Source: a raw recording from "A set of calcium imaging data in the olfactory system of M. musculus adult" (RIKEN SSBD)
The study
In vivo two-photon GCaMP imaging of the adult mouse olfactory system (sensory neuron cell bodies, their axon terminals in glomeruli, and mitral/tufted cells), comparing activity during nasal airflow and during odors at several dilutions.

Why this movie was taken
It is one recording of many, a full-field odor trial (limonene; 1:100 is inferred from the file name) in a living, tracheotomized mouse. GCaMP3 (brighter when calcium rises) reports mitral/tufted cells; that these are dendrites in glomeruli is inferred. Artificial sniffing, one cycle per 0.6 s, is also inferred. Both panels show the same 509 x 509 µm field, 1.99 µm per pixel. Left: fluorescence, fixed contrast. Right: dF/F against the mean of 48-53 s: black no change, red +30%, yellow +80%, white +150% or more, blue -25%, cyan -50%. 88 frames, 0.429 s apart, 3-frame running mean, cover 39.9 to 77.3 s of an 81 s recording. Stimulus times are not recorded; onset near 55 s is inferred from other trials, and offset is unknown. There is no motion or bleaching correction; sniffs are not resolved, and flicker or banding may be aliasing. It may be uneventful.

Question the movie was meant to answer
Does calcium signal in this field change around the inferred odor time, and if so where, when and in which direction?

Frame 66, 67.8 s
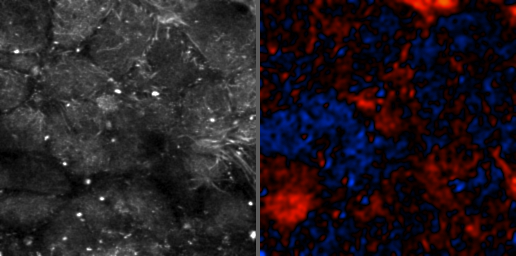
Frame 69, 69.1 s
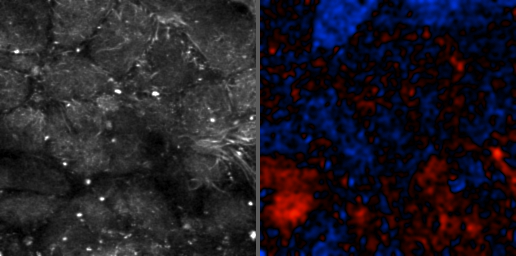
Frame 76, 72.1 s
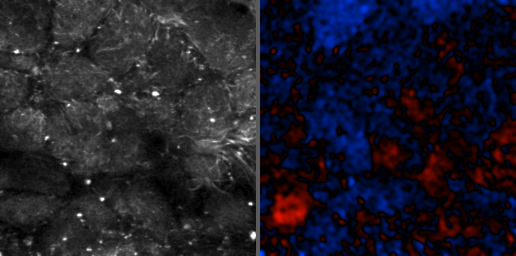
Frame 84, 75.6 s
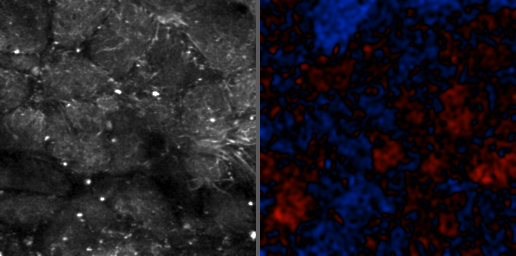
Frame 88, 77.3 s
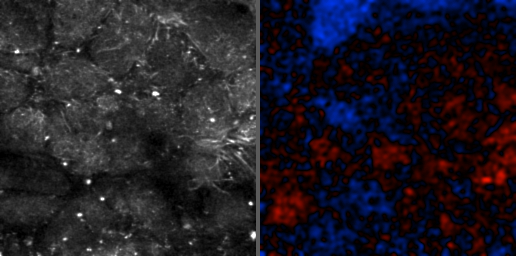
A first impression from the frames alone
Glomeruli excited by odor swing to a sustained, sharply bordered low after offset that never recovers in the movie. Seen: tufts in the round glomerulus peak about 53% above reference at 57.1 s, fall about 12% below it by 68.7 s, and are still low at 77.3 s. The upper-edge patch does much the same. The size of the earlier response does not predict the undershoot: the small central territory exceeded 100% but returned only to reference, and a lower glomerulus stayed raised instead. Notes record the same lows in both repeat trials and tissue movement below a micrometre. Known: airflow alone drives sensory axons in about half of glomeruli. Inference: limonene may leave some receptor channels adapted so that their airflow-driven tone is lost, or some glomeruli may receive long-lasting inhibition. A low of nine seconds or more is far longer than GCaMP3 decay.

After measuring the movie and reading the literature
Odor-excited glomerulus goes quiet after the odor ends
In three of three limonene trials in one mouse, one smell-processing unit of the olfactory bulb that brightens during the odor drops about a fifth below its earlier level when the response ends and stays there for the nine seconds still recorded, but without a no-odor trial we cannot say how much of this the odor itself causes.

What is missing comes first: no blank-air trial is available, so the low cannot be firmly assigned to the odor, and nothing here tests a mechanism.

Each glomerulus gathers sensory axons of one receptor type, and many also respond to moving air, so unscented sniffs can hold one at a standing level. The question is whether the low after limonene is real and whether it looks like loss of that level.

The low is real. In the wedge-shaped glomerulus at the top of the field, signal climbs to about +60%, decays, then falls within about a second near 68 s to about -19% and stays near there to 77 s. It does so in 3 of 3 trials: -17.8, -17.8 and -18.8%. On the unsubtracted scale it is about -13%. It keeps the glomerulus's texture and border while neighbours change by 0 to -4%. Brightness relative to neighbours returns before the next recording. Averaging three frames cannot make a nine-second low. But of six excited territories only this one stays low throughout; the upper-right edge recovers by about half, and one stays raised.

Sniffs of 0.6 s sampled every 0.429 s should alias to 0.664 Hz, and a peak appears at 0.65-0.66 Hz here in 3 of 3 trials. Afterwards the raw rhythm falls to 0.54, 0.73 and 0.62, with phase kept. Air drive is thus visibly present and weaker. This is compatible with the first reader's idea, and with published habituation attributed to the periphery (PMC4585128).

Several measurements speak against a strong version. Corrected for the glomerulus's own dimming, the rhythm ratio is 0.69, 0.90 and 0.78. The rhythm was already falling before odor, and a linear trend would account for its loss in two of three trials. The right-middle glomerulus loses rhythm (0.46, 0.90, 0.75) without a comparable low. Brightness too was declining: a straight line predicts all of the low in trial 1, about half in trial 2 and about 70% in trial 3; a saturating decline predicts less, and the pre-odor data cannot choose. The abrupt flat plateau and recovery next door favour an odor after-effect, but do not prove it.

The source is probably Iwata and colleagues (Neuron 2017), which I could not open; Figure S4A-B may show this. In the passages I read, habituation was measured as a weaker later odor response; I did not find a post-odor loss of air-driven level. I rate this as a reproducible but modest new case of a known kind: one mouse, one field, one odor, mainly one glomerulus.

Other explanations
1. Continuing airflow adaptation or drift that the odor merely masks (about 30% as main cause; likely contributor). Decisive test, blank air, unavailable. For: pre-odor decline 0.40-0.85%/s; straight-line prediction -18.6, -8.6 and -13.3% against -18.1, -18.0 and -18.8% observed; rhythm also declining. With any saturating decline (tau 5-40 s) the prediction is 0 to -12.5%, and pre-odor data cannot choose between these fits (rms nearly equal). The suppressed glomerulus also ends at -8 to -10%, no lower than its own linear trend. Against: in 2 of 3 trials even the straight line falls short; the signal is flat or slightly rising after 69 s (+0.1 to +0.4%/s); the edge patch recovers.
2. Bulbar inhibition, including presynaptic, or after-hyperpolarization (about 15%). Compatible with every measurement here and untested. Against postsynaptic forms: PMC8059884 found output suppression nearly always accompanied by reduced glutamate.
3. Motion, focus, bleaching (under 5%). Border, unchanged neighbours, tiny shift, return between trials. Z-motion not measured directly.
4. Hemodynamic absorption or autofluorescence/pH (under 5%). No second channel; glomerular border argues against it.

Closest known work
NEAREST: PMC4585128 (opened, passages): 30 s odor lowers later mitral/tufted GCaMP2 glomerular odor responses to about 70% at 1 min, recovering by 6 min, attributed to peripheral adaptation. Same: glomerular output calcium after prolonged odor. Left as new here: a low in resting (air) level with weaker sniff rhythm, if the odor causes it.
PMC8059884 (opened, passages): mitral/tufted suppression nearly always with reduced glutamate, possibly sensory adaptation. Differs: scored only to 0.5 s after offset.
PMC13116878 (opened, passages): glomerulus-specific basal activity, partly airflow-driven; cites Iwata 2017 for airflow responses. Differs: minutes; half-hour odor.
PMC7198493 (opened, passages): OMP-deficient sensory neurons silenced by repeated odor or puffs. Differs: mutant slice.
PMC5951802 (opened, passages): habituation during odor; bleach fit used pre and post odor, which would tend to remove such a low.
PMC3578271 (opened, passages): ON, OFF, INHIBITED juxtaglomerular responses. OFF is a rise.
PMC6597857, PMC7335155, PMC4219419, PMC8275716, PMC8127944: opened, passages; nothing matching found.

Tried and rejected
Cumulative bleaching rejected. Lateral motion rejected. Reference-window choice as cause rejected. Response size as predictor rejected. Pre-odor rhythm as predictor: weak. Complete loss of airflow drive rejected: 54-73% of raw rhythm remains. Withdrawn from my first draft: that rhythm loss is specific to excited glomeruli with a low; the right-middle glomerulus contradicts it. Positive values decoded from the color panel did not match the gray panel and were not used.

